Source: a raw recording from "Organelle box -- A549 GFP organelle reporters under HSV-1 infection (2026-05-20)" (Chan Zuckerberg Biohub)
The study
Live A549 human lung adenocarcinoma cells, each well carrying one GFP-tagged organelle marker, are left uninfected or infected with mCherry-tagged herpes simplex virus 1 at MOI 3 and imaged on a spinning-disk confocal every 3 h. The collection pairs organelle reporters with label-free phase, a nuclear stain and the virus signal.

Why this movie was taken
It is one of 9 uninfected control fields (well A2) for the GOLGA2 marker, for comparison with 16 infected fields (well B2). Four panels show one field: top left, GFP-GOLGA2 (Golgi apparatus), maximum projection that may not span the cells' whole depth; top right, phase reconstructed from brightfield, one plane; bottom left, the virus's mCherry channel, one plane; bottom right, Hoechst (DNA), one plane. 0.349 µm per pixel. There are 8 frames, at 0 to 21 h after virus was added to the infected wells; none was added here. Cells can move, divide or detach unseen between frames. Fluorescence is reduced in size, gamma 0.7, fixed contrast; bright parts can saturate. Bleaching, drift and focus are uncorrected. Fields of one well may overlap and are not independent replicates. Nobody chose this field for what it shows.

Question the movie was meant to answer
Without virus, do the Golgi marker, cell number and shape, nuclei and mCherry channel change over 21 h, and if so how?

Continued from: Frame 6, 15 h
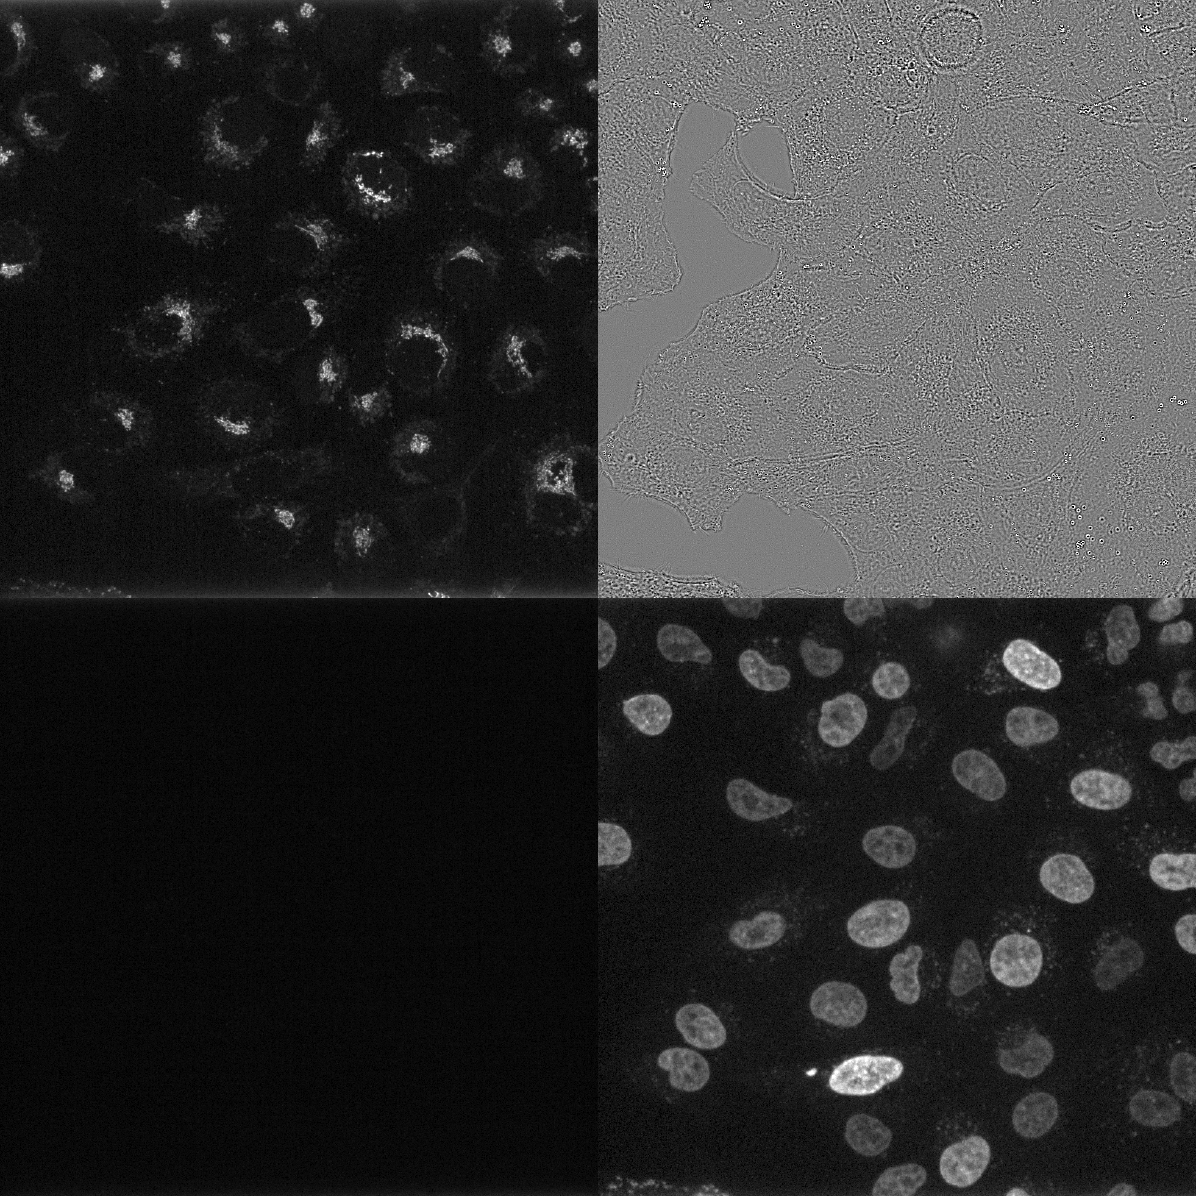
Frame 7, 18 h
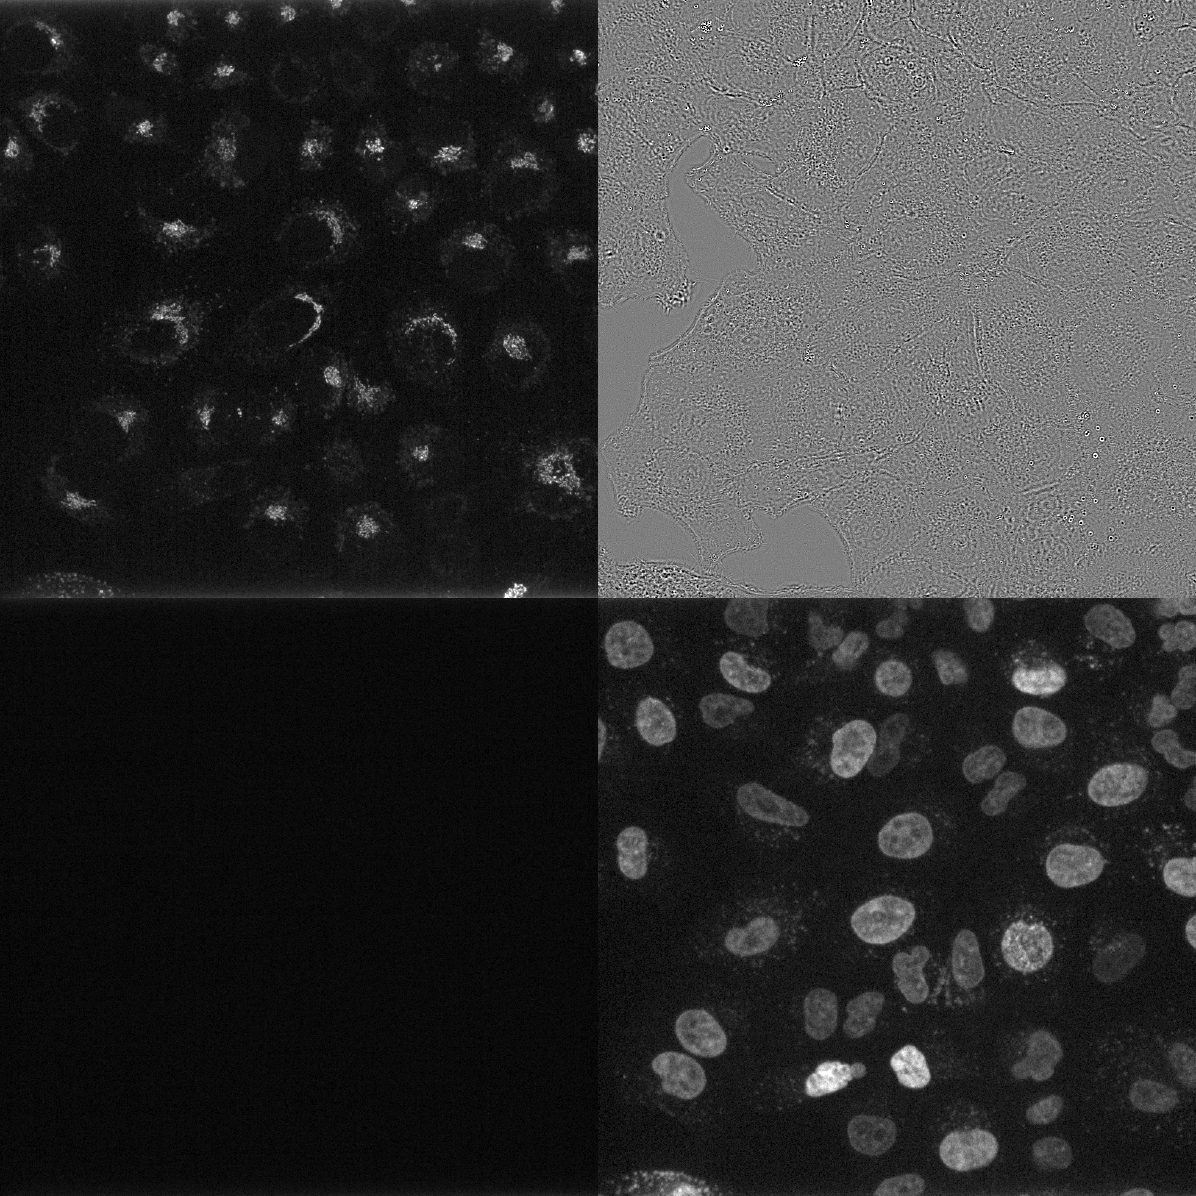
A wave of divisions has passed through the sheet, so growth continues as free substrate shrinks. The cell with the broken-ring Golgi now has two smaller nuclei, each with compact GOLGA2, supporting a premitotic Golgi change. In the central island, another new pair carries Golgi on opposite outer sides, with puncta between, probably fragments not yet regathered. Its neighbour's compact Golgi has stretched into a thin, smooth arc along an uncondensed nucleus.

The very bright nucleus has also become two bright nuclei, one with a dimmer bud, so dying is now unlikely. The compact DNA body is no longer separate, so the bud could be that DNA, loosened and carried into one daughter, or newly missegregated chromatin; GOLGA2 there stays dim and scattered. A lower-right nucleus has probably divided too. The rounded cell has respread near two small nuclei with the same faint, diffuse GOLGA2, favouring mitosis over death or detachment.

The central arc-shaped Golgi now surrounds a round nucleus with coarse, thread-like DNA, suggesting prophase. Near the top, a bright cell's compact Golgi has faded to a haze with a few puncta, which may also herald mitosis.

Crawling cells have closed the small upper-left hole and narrowed the adjoining gap. mCherry remains dark.

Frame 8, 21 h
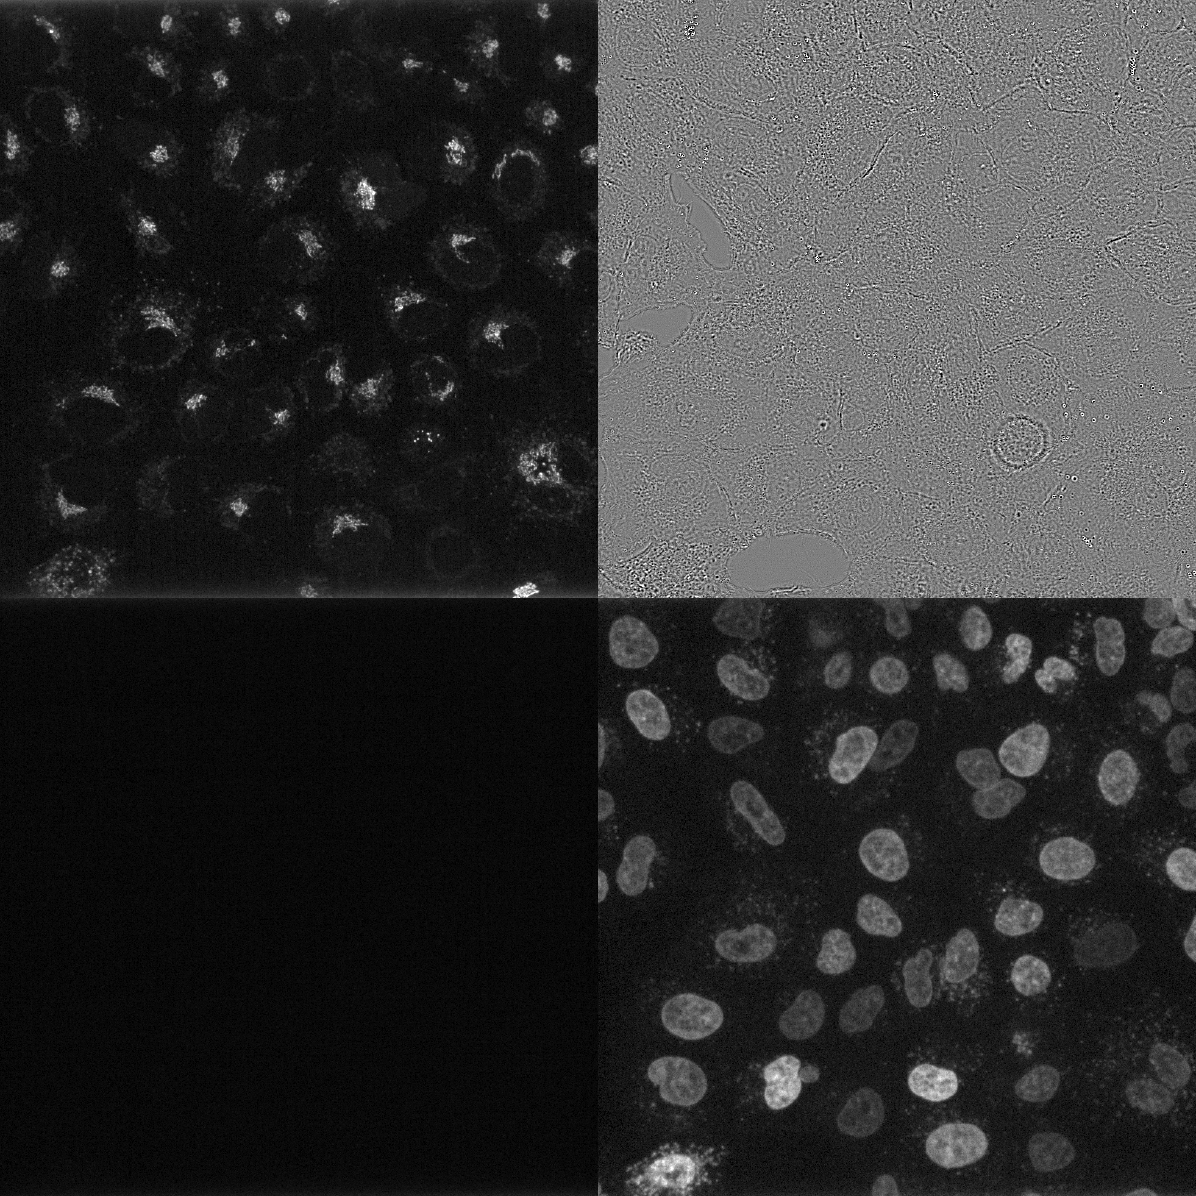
The division wave continues as the sheet nears confluence. The cell with thread-like DNA has become two small nuclei, one beside a compact GOLGA2 cluster and one half-ringed by a broken ribbon, confirming prophase. Its neighbour with the smooth Golgi arc has also divided, and the bright nucleus near the top is now two lobed ones with small regathered Golgi. A lower-right cell has rounded, its compact GOLGA2 replaced by discrete puncta around faint, clumped DNA, probably mitosis partly above the imaging plane. The former bridging cell's compact Golgi has spread into a broken arc around its nucleus, perhaps entering the same premitotic state.

The earlier central daughters have lost the puncta between them, consistent with regathering. The broken-ring cell's daughters now have touching nuclei beside one bright GOLGA2 cluster, so their Golgi may merely adjoin, or cytokinesis may have failed. The budded nucleus persists with dim, scattered GOLGA2.

A cell now largely in view at the lower-left border has many puncta that partly coincide in the GOLGA2 and Hoechst channels, so some are probably autofluorescent or dye-filled lysosomes rather than scattered Golgi.

Spreading cells leave only small holes. Without virus, then, most marked Golgi scattering accompanies the cell cycle and reverses, though abnormal cells keep it; mCherry stays dark throughout.

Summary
A549 cells keep a Golgi ribbon beside the nucleus, built by vesicle tethering (including GOLGA2) and dynein-driven gathering. Without virus, these cells crawled, spread and divided, turning separate islands covering about two-thirds of the field at 0 h into a nearly confluent sheet at 21 h.

Early divisions (0–9 h) included one followed in stages. A cell with a compact Golgi at 3 h had rounded at metaphase by 6 h with GOLGA2 dispersed, and its two daughters had compact Golgi by 9 h. In other work, CDK1 drives this disassembly, in part by phosphorylating GM130 so that importin-α displaces p115 (PMC6754406), and its inactivation permits reassembly.

From 9 to 15 h, migration and contact between islands dominated, with one probable division at the top-right corner by 15 h. One bridging cell kept its Golgi on its leading side as it closed a gap.

A second cluster of divisions followed at 15–21 h. One Golgi had opened into a broken ring by 15 h, before visible chromatin condensation, and its cell's nuclei had doubled by 18 h. Most daughters with a distinct Golgi regained compact clusters, but a few cells stayed dim or scattered.

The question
The movie answers this clearly for this field, but only qualitatively. Compact juxtanuclear Golgi predominate throughout; most marked dispersal goes with division and reverses (3, 6, 9 h; 12, 15, 18 h), with persistent exceptions. Some puncta in one border cell appear in both the GOLGA2 and Hoechst channels and are probably not Golgi. Nuclei rise from roughly 34 to about 60, counting those cut by the edge, through division and some migration into view. Cells go from islands to a crowded sheet (0 versus 21 h). Nuclei vary in shape, some indenting or relaxing, without a uniform change. mCherry stays dark with no upward trend, whereas an infected field at the same contrast is clearly positive from 6 h; signal below the fixed display contrast cannot be excluded. Three-hour gaps hide most divisions, and uncorrected bleaching and expression differences prevent judging GOLGA2 amount.

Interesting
1. The cell with the very bright nucleus divided between 15 and 18 h, leaving a budded daughter, although its GOLGA2 stayed dim and scattered. A compact DNA body, probably the small bud seen at 0 h, accompanied it until 15 h and was no longer separate at 18 h, so the daughter's bud may be that DNA rather than a new error. The cell may be polyploid and prone to missegregation; I am moderately sure of the lineage, less of its ploidy. Frequent imaging with histone and centromere markers, plus a second Golgi marker, would test this and separate weak reporter expression from true dispersal.

2. Rings or arcs along the nucleus preceded division in three cells: one ring at 15 h, one arc present from 6 h until prophase at 18 h, and one thin arc at 18 h. The bridging cell had a similar arc at 21 h. In RPE1 cells the Golgi spreads along the nuclear envelope in S phase and largely encircles the nucleus in G2 (PMC7290758), so these shapes may mark cell-cycle stage, with G2 ribbon unlinking added. This is suggestive only, as an arc can be ordinary remodelling. A FUCCI reporter with imaging every 10 minutes would show the timing.

3. A large Golgi near the right edge surrounded a rounded, GOLGA2-poor centre by 9 h, still present at 21 h and sometimes holding a small GOLGA2 spot. It may be the pericentriolar zone, or else a vacuole, lipid droplet or lamellar body. Confidence is low. A centrosome marker, LysoTracker, neutral-lipid dye and electron microscopy could identify it.

